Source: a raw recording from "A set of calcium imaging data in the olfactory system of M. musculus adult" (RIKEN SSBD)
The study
In vivo two-photon GCaMP imaging of sensory neurons, their axon terminals in glomeruli, and mitral/tufted cells, comparing activity during nasal airflow (natural breathing, artificial sniffing or continuous flow) and during odors at several dilutions.

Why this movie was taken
It is one of several running-wheel recordings of mitral/tufted cells (dendrites in glomeruli, inferred) expressing GCaMP6f (Thy1 line), scanned as a narrow strip to follow single sniff cycles. Awake natural breathing is inferred from the file name, although the archive title says artificial sniffing. No odor is listed; sniff times are unknown. Both panels show the same 449 x 24 µm strip. Top, gray: fluorescence, fixed contrast, lightly smoothed. Bottom: dF/F against the whole-movie mean, not a resting baseline (5 µm blur; detector offset not subtracted): black no change, red +30%, yellow +80%, white +150% or more, blue -25%, cyan -50%. 439 frames, 0.034 s apart, cover 60.0 to 74.9 s of a 480 s recording. Motion and bleaching are not corrected, so movement can mimic signal changes. The excerpt was not chosen for its content and may be uneventful.

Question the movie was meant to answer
Does mitral/tufted calcium fluorescence vary over time in a mouse on a running wheel without a listed odor, and if so, where along the strip and with what timing?

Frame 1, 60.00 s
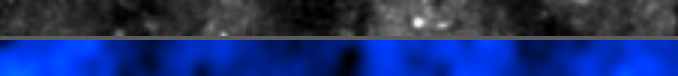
Mitral and tufted cells, the output neurons of the olfactory bulb, each normally send one apical dendrite into a single glomerulus, where axons of sensory neurons sharing one odorant receptor excite it. Periglomerular and granule cell inhibition shapes the resulting spikes. Other work shows that breathing paces this circuit even without added odor (PMC7378796), because inhaled air carries background odorants and many sensory neurons also respond to airflow pressure. GCaMP6f reports the calcium that enters with spikes and dendritic depolarization; in one Thy1 line its cortical signals halve in about 0.14 s (PMC4177405), so rapid sniffs should be damped but not erased. The recording tests whether these cells fluctuate in an awake mouse with no listed odor, and whether different glomeruli share timing.

The strip probably crosses several glomeruli, since patches of brighter, mottled neuropil, about 70 to 100 µm long where both edges are visible, alternate with dim gaps; mouse glomeruli have a median effective diameter near 78 µm (PMC12686850). The compact bright spots right of centre could be labelled dendrites or small cell bodies.

The cells now appear to be in a relatively low-calcium phase: GCaMP6f lies below its movie mean along most of the strip, by a fifth to a quarter at the left end, around the bright spots and at the far right, by about a seventh in the patch left of centre, and less in the dim gaps, where detector offset may mute changes. This could be a trough between breaths or bouts of activity, but a small focus shift could also dim the strip, and one frame cannot separate them.

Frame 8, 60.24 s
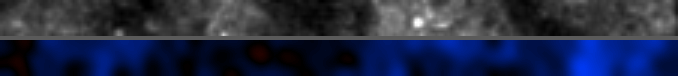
Mitral and tufted cells in all the brighter patches start refilling with calcium together, probably as a new volley of sensory input makes them fire. GCaMP6f first sank slightly further, reaching its low at about 60.07 to 60.14 s, then turned upward everywhere within a single frame, by 60.17 s, and climbed for roughly 0.1 s. That is about as fast as GCaMP6f can rise, so a short burst following an inhalation is plausible, though no breathing trace confirms it.

The onset is shared but the size is uneven. The left end goes from over a quarter below its mean to just under it, and the patch left of centre, from a fifth below, gets there too. The patch holding the bright spots remains nearly a tenth below, and the far right still about a seventh. Glomeruli therefore seem to share the drive and its timing to within about 0.03 s, and differ mainly in how strongly they respond.

The bright spots barely move, which argues against a large sideways shift; a change in focus is still possible. The early low now looks more like a trough before a rise than a steady state.

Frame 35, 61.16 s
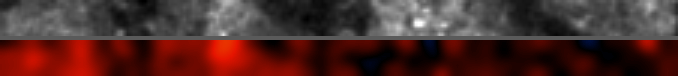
Mitral and tufted cells along the strip probably receive a stronger shared excitation, after which their glomeruli part ways. The recovery described earlier stalled: GCaMP6f stays mostly below its mean until 60.54 s, then climbs to about a tenth or more above it in every brighter patch by 60.68 s. Such a fast, wide rise fits a volley of sensory input, perhaps from one or more sniffs.

The patch with the bright spots averages a fifth above its mean near 60.85 s, with its left side higher, and is only slightly above it by 61.16 s, a fall compatible with GCaMP6f decay once firing slackens. The left end peaks at over a quarter above near 60.88 s and stays raised. The patch left of centre is only a tenth above at 60.85 s and has reached about a fifth now, with one part nearly 40% up. Different receptor inputs or local inhibition could produce these offsets.

A uniform focus shift cannot easily make one patch fade as another brightens, although uneven tissue motion could. Without a breathing trace, the sniff link remains a guess.

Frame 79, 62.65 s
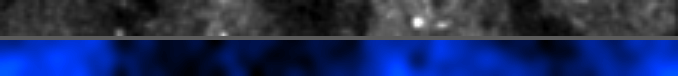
Mitral and tufted cells fall from their shared high and, after a weaker recovery, lose calcium abruptly again, probably because firing pauses when sensory drive lapses or local inhibition takes over. The patch left of centre peaks last, about a quarter above its mean at 61.26 s, and is still raised when the left end nears its mean at 61.39 s. By 61.67 s all patches are slightly below their means. A second shared rise then peaks near 62.28 s, with the left end and the patch left of centre nearly a fifth above and together in time, the bright-spot patch an eighth above, and the far right a tenth above slightly later.

GCaMP6f next drops, within about 0.23 s, from a tenth above its mean to about a fifth below at the left end and in the patch holding the bright spots, with the far right close behind. The patch left of centre dips only slightly, unlike in the opening trough, so these glomeruli are not locked into one fixed pattern. The main bright spot stays nearly in place, which argues against a large sideways shift, although a small or tilted focus change could contribute. Breathing remains a plausible but untested pacemaker.

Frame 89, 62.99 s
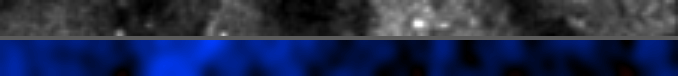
Mitral and tufted cells in different glomeruli briefly move in opposite directions, probably because a new excitatory volley reaches some while others are still losing calcium. At the left end and around the bright spots, GCaMP6f sinks to about a quarter below its mean at 62.72 to 62.76 s, and the far right to nearly a fifth. By 62.82 s the bright-spot patch and the far right have regained about half of that and the left end about a third. After a brief plateau, the bright-spot patch and far right are only slightly below their means at 62.99 s, with the left end about a tenth below.

The patch left of centre instead keeps declining, from just under its mean to about a fifth below at 62.93 s, before it too begins to turn. This slope fits GCaMP6f decay with little new firing, so its shallow dip in the last note was the start of a late trough rather than a skipped one. It has now been late at one peak and one trough, but it rose together with the left end near 60.2 and 62.2 s, so any lag is not fixed.

A uniform focus change would not easily produce opposite trends, but uneven tissue motion could contribute to the quick rebound.

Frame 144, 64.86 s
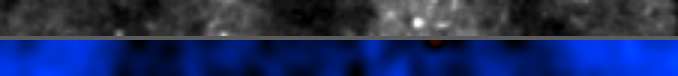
Mitral and tufted cells in different glomeruli take turns at higher calcium before a shared fall, which suggests that each glomerulus weighs common drive and local inhibition differently. Near 63.2 s the left end, bright-spot patch and far right rise together; the first two only just pass their means, while the far right reaches about a seventh above. The bright-spot patch then dips by about as much at 63.64 s while the far right returns to a seventh above, and is slightly above its mean at 63.95 s. The patch left of centre, near its mean at 63.95 s, jumps to over a fifth above within about 0.13 s, at 64.08 s, when the far right peaks as well. It then stays raised for half a second, with a second peak at 64.59 s. A fast onset followed by a plateau suggests a volley and then continued firing.

From about 64.66 s every patch falls. By 64.86 s both ends of the strip are about a fifth below their means; the patch left of centre drops as far but from a higher start, so it ends less than a tenth low. The bright-spot patch loses least, from about its mean to a tenth below. Firing probably paused in most glomeruli, but tilted tissue movement could also dim the ends, and the link to breathing remains untested.

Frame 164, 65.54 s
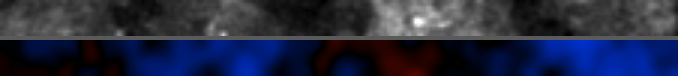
Mitral and tufted cells pass through a low-calcium phase along the whole strip that is broken by small, shared bumps, probably brief volleys riding on a weak overall drive. By 65.10 s the bright-spot patch and the patch left of centre have joined the low ends, at 15 to 23% below their means. GCaMP6f then stays low until about 65.31 s, but not flat: the left end and bright-spot patch regain up to a tenth at about 64.93, 65.20 and 65.41 s, with smaller steps in the other two patches at the last two. These bumps are several times larger than frame noise and 0.2 to 0.3 s apart, close to awake breathing, and other work finds that each sniff produces a small response in all glomeruli even without odor (PMC3610170). They are candidates for single sniffs, although no breathing trace tests that.

Between 65.31 and 65.54 s, the left end and the bright-spot patch climb back to about their means. The patch left of centre remains a tenth below and the far right a seventh, so the same volleys lift some glomeruli less.

The deepest lows, near 60.1, 62.7 and 65.1 s, are about 2.5 s apart. That is far slower than breathing, so these swings probably reflect changes in sniffing, inhibition or arousal, or tissue movement, rather than single breaths.

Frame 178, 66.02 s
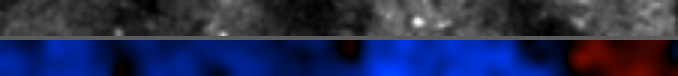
Mitral and tufted cells in different glomeruli take brief, staggered turns, probably because successive volleys of sensory drive recruit different ones. GCaMP6f at the left end jumps to about a seventh above its mean at 65.72 s, as the bright-spot patch rises slightly above its own. The left end falls back to its mean within 0.1 s and has a smaller bump at 65.89 s before sinking about an eighth below. The bright-spot patch is an eighth below its mean by 65.85 s and nearly a fifth below now.

The far-right neuropil rises from a tenth low at 65.85 s to about a seventh above its mean at 65.95 s, alongside the left end's second bump and a small upturn in the other two patches. It therefore seems to join the next shared volley, about 0.2 s after the first, rather than answer the first one late. Other work shows that glomeruli can prefer different sniff phases (PMC7378796), but a delay this long could also be a whole rapid sniff, and no breathing trace tests either.

The patch left of centre takes only a weak part, nearing its mean at 65.89 s and staying low otherwise. The bright spots stay in place, although a tilted focus change could still exaggerate the opposite trends.

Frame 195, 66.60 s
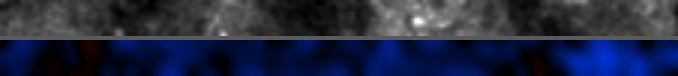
Mitral and tufted cells slip back into a low-calcium phase along most of the strip, then begin to recover together, probably because sensory drive lapses and then returns to all their glomeruli. A small shared bump near 66.12 s lifts the left end and the two middle patches by 7 to 12 points but does not last. The far-right neuropil goes from slightly raised to an eighth below its mean by 66.23 s and over a fifth below at 66.46 s, at a pace compatible with GCaMP6f decay once firing stops.

The left end, a sixth below its mean at 66.09 s, stays near its mean from 66.19 to 66.36 s, then dips a tenth below. The patch left of centre is about a sixth below from 66.26 to 66.50 s, and the bright-spot patch over a fifth below at 66.46 s. From 66.50 to 66.57 s all four patches turn up by about a tenth together, so that by 66.60 s the left end is close to its mean and only the far right remains over a tenth low. A rise shared this closely is better explained by a common volley, or a common movement, than by local inhibition.

This low, only about 1.4 s after the one near 65.1 s, weakens the idea of a regular 2.5 s rhythm.

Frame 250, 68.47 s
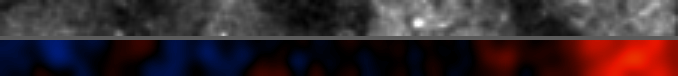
Mitral and tufted cells at the far right end the interval with a strong, local calcium rise, probably because their glomerulus receives a burst of sensory drive that its neighbours miss or that inhibition suppresses in them. GCaMP6f there sits just below its mean until 68.27 s, then jumps within about 0.1 s to a quarter above on average, over a third in its outer part, and holds there until now. This is clearly larger than its earlier brief turns. The left end and the patch left of centre meanwhile slip slightly below their means, and the bright-spot patch stays near its own.

Before this, the shared low lifted in a rise that the left end began, by 66.74 s, and that all four patches reached by 67.01 s at about a seventh above their means; it was gone by 67.21 s. The patch left of centre rose with the others. The left end next rose alone, to a sixth above its mean at 67.72 s, while the far right lay a tenth below; the bright-spot patch followed at 67.79 s, and a weak shared elevation lasted until about 68.23 s.

The far right shifts sideways by less than half a micrometre during its jump, so sideways movement explains it poorly, though a local focus change cannot be excluded.

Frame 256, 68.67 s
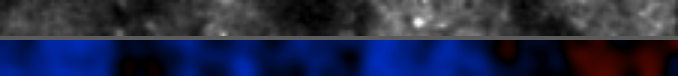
Mitral and tufted cells at the far right lose their local burst after a plateau of barely 0.15 s, probably because firing stops as sensory drive ends or inhibition follows it. GCaMP6f there slides steadily from about a quarter above its mean to only just above it in 0.2 s. If the earlier lows approximate rest, about two fifths of the elevation is gone, a pace that GCaMP6f decay alone can explain.

The right edge of the bright-spot patch keeps a weaker rise until about 68.61 s, so neighbouring neuropil may have caught a smaller share of the drive. The rest of that patch is at most slightly raised at 68.50 to 68.54 s, then falls to about an eighth below its mean. The left end sinks similarly, and the patch left of centre less.

The drop now spans the strip, so the far right stays highest mainly because it started highest. A shared pause in firing fits; the bright spots stay in place, but a slight focus shift could add to such a common fall.

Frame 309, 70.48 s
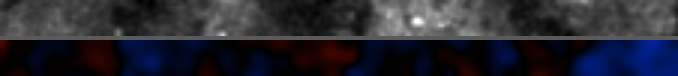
Mitral and tufted cells in the bright-spot patch start a new rise almost at once, and those in the patches further left join about 0.3 to 0.5 s later, probably because separate volleys recruit their glomeruli. GCaMP6f around the bright spots leaps from about an eighth below its mean to an eighth above within 0.07 s, by 68.74 s, and stays raised until 69.32 s, while the left end and the patch left of centre are still low at 68.98 s. The patch left of centre reaches an eighth above at 69.18 s and the left end a tenth above at 69.32 s. A step followed by half a second of elevated calcium suggests sustained firing.

The far right keeps losing calcium to just below its mean, with only a small rise at 69.15 to 69.22 s, perhaps because inhibition or adaptation after its recent burst blunts the drive.

By 69.59 s most of the strip is below its mean again, and by 69.80 s the three left patches are about a sixth below while the far right stays near its mean. The left end remains low, and at 70.34 to 70.38 s the bright-spot patch and far right dip about a seventh below too, before all but the far right return close to their means. The staggered onset argues against a uniform focus shift.

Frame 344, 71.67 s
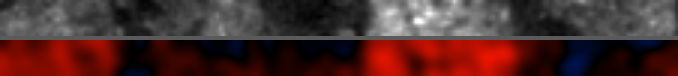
Mitral and tufted cells at the left end go through two calcium rises about a second apart, and those in the bright-spot patch, weaker in the first, dominate the start of the second, probably because the later volley recruits their glomerulus more strongly. GCaMP6f at the left end climbs from near its mean to nearly a quarter above it by 70.65 s, while the bright-spot patch rises about an eighth. The left end then sinks, apart from a small bump at 70.92 s that the patch left of centre shares, to about a fifth below at 71.26 s, a pace compatible with GCaMP6f decay once firing stops. The patch left of centre dips too.

After a low lasting to about 71.46 s, the bright-spot patch jumps to nearly a quarter above its mean within 0.07 s. The left end starts up in the same frame but from a deeper low, and reaches a sixth above only at 71.67 s. The other two patches stay near their means. Both rises respect patch borders, as glomerular input would. The main spot shifts or changes shape by 1 to 2 µm, but only at about 71.63 to 71.70 s, after the jump, so this movement cannot have started it, though it may distort the later level.

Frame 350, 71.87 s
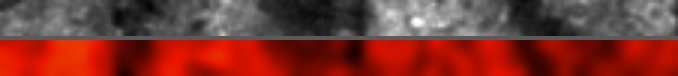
Mitral and tufted cells in successive glomeruli join a rise that becomes nearly strip-wide, probably because volleys of sensory drive recruit them one after another. The left end and bright-spot patch were already raised. The patch left of centre follows: GCaMP6f there climbs from slightly above its mean at 71.74 s to over a quarter above it now. The far right is last, staying near its mean until about 71.80 s, then gaining over a tenth in the last two frames. The left end also climbs further, to nearly a third above its mean, while the bright-spot patch holds at about a quarter, so its cells probably keep firing enough to offset calcium removal.

The order here is bright-spot patch and left end, then left of centre, then far right, so the patch left of centre is not always the latest. A spot at its edge fades and returns with small tissue movements while the patch keeps brightening, so movement alone explains this rise poorly. The last patch starts about 0.3 s after the first, which could be a long delay within one sniff or two successive sniffs, but breathing is unrecorded.

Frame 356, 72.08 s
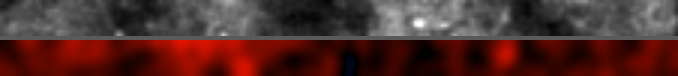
Mitral and tufted cells across the strip lose most of their shared calcium rise, probably because firing slackens as sensory drive ends or inhibition follows it. GCaMP6f in the bright-spot patch drifts down from nearly a quarter above its mean, with a last faster step to only just above it. The left end stays high until about 72.01 s, then falls from over a quarter above its mean to about an eighth. The far right gains a little more, to over a fifth above at 71.97 s, before fading too.

The patch left of centre starts falling early but levels off at about a fifth above its mean and ends highest. Some continued firing there could offset calcium removal.

The left end's final drop would halve its elevation above the deepest lows in about 0.17 s, which GCaMP6f decay can explain without movement, so firing there probably stopped abruptly. A small spot at the right edge of the bright-spot patch remains raised but flickers, so it could be an active dendrite or one shifting in focus.

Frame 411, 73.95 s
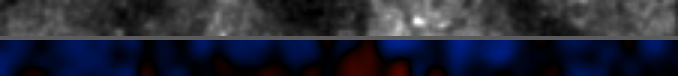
Mitral and tufted cells in the bright-spot patch are raised longest, then lose calcium while both ends of the strip gain it, probably because glomeruli receive separately timed sensory drive and inhibition. A brief dip to just under the mean in three patches at 72.31 s ends the earlier rise. GCaMP6f around the bright spots then climbs to about an eighth above by 72.42 s and a sixth above by 72.69 s; the far right joins for 0.2 s from 72.52 s at up to an eighth above, the left end more weakly, and the patch left of centre not at all. All settle near their means by 72.99 s. In the next weak rise the bright-spot patch peaks first, at 73.23 s, and the others at about a tenth above near 73.37 s.

As those others peak, the bright-spot patch falls, reaching nearly a fifth below its mean by 73.54 s and staying there to 73.74 s. The patch left of centre is modestly low, while the left end and far right rise to an eighth above near 73.65 s. Inhibition of firing could produce this split; the drop is steep for GCaMP6f decay alone, so uneven tissue movement could contribute.

The raised ends then fade and the bright-spot patch partly refills, leaving most of the strip slightly low. The dim gap beside that patch brightens a little at its border, suggesting a small tissue shift now.

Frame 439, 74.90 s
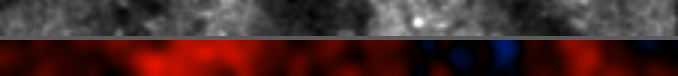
Mitral and tufted cells in successive glomeruli gain calcium one after another, probably because each receives separately timed sensory drive, or local inhibition releases them at different moments. GCaMP6f at the far right rises first, to about a sixth above its mean by 74.15 s, and stays raised to the end. The bright-spot patch follows weakly at 74.25 s, then the left end at about 74.36 s, both less than a tenth above.

The patch left of centre returns from slightly low to about its mean by 74.32 s and hovers there until 74.80 s, then jumps to a fifth above within 0.07 s and ends highest. The bright-spot patch has meanwhile slipped back to about its mean. Some 0.7 s separates this jump from the far-right rise, long enough for several sniffs, so the two are probably separate events rather than one delayed response.

The patch left of centre moves sideways by well under a micrometre during its jump, so such movement explains it poorly. Across the excerpt, fluorescence does fluctuate without a listed odor, mostly together but often staggered between patches; whether sniffing paces it remains untested.

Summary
Mitral and tufted cells receive sensory input through dendrites in glomeruli, while periglomerular and granule cells inhibit them. GCaMP6f follows the resulting calcium but damps rapid firing. In this awake mouse, calcium rose and fell by up to about a quarter to a third around its movie mean in sharply bordered patches, about 70 to 100 µm long where both edges are visible, that probably correspond to glomeruli. Nearly three quarters of the variation was common to all patches, with no consistent lag; the rest was separate.

A broad low near 60.1 s gave way to a shared rise at 60.7 s, after which patches peaked at different times; a second shared rise came at 62.28 s. Further lows came near 62.7, 65.1 and 66.5 s. Around 62.8 s the patch left of centre fell while its neighbours recovered. The far right had a brief rise of its own, a quarter above its mean, at 68.37 to 68.47 s. Rises in the bright-spot patch and left end from 71.5 s became nearly strip-wide by 71.87 s, then faded by 72.08 s. The patches last rose in sequence from 74.15 to 74.90 s. On top of these slow changes lay a weak ripple of a few percent at about 4 to 6 per second, shared between patches. Sensory volleys and inhibition probably drive these changes, but neither was measured.

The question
Yes for variation over time and place; no for its link to breathing. Fluorescence clearly varies without a listed odor, along most of the strip and especially in the brighter neuropil: the left end, the patch left of centre, the bright-spot patch and the far right. The frame at 60.00 s shows a broad low, 62.99 s unequal recovery from the next, 66.60 s a shared recovery from the low at 66.46 s, 71.67 s two raised patches, and 74.90 s the patch left of centre highest.

Most of the change is slow, on scales of about 0.8 to 2.5 s, without a steady rhythm. Individual rises often took 0.1 to 0.3 s. Patches usually changed together to within a frame, but single events were offset by 0.1 to 0.7 s. Sideways movement was mostly under 1 µm and explained less than a tenth of any patch's variation, so it is not the main cause; changes in focus were not measured. The 4 to 6 per second ripple has the speed expected of awake sniffing, but without sniff times the movie cannot show locking.

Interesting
1. Neighbouring patches sometimes change in opposite directions (62.8 and 73.5 s), and the far right can rise alone (68.37 s). This could reflect inhibition between glomeruli or differently timed receptor input. Confidence is moderate to high that the patches differ, low on the cause. Imaging sensory axon terminals alongside mitral/tufted cells, with a calcium-independent reference to track movement, and then silencing periglomerular or granule cells would separate these.

2. A small ripple at about 4 to 6 per second is shared by all patches, seen as bumps 0.2 to 0.3 s apart from 64.9 to 66.2 s. Other work finds that each sniff produces a small response in all glomeruli without odor (PMC3610170), so these may be single sniffs. Other wheel recordings of this set show similar fast power. Confidence is moderate that the ripple is real, low on its cause, because the dim gaps share it and tissue also moves at these rates, though mostly not in step with it. Recorded sniffs and a nostril block would test it.

3. Broad lows recur irregularly, 1.4 to 2.6 s apart in the early part, slower than awake breathing. Arousal, running, changing sniff rate or focus could set them; cholinergic input strongly supports basal glomerular activity in awake mice (PMC13116878). Confidence is low; recording breathing, wheel speed and pupil size, and blocking acetylcholine receptors, would help.

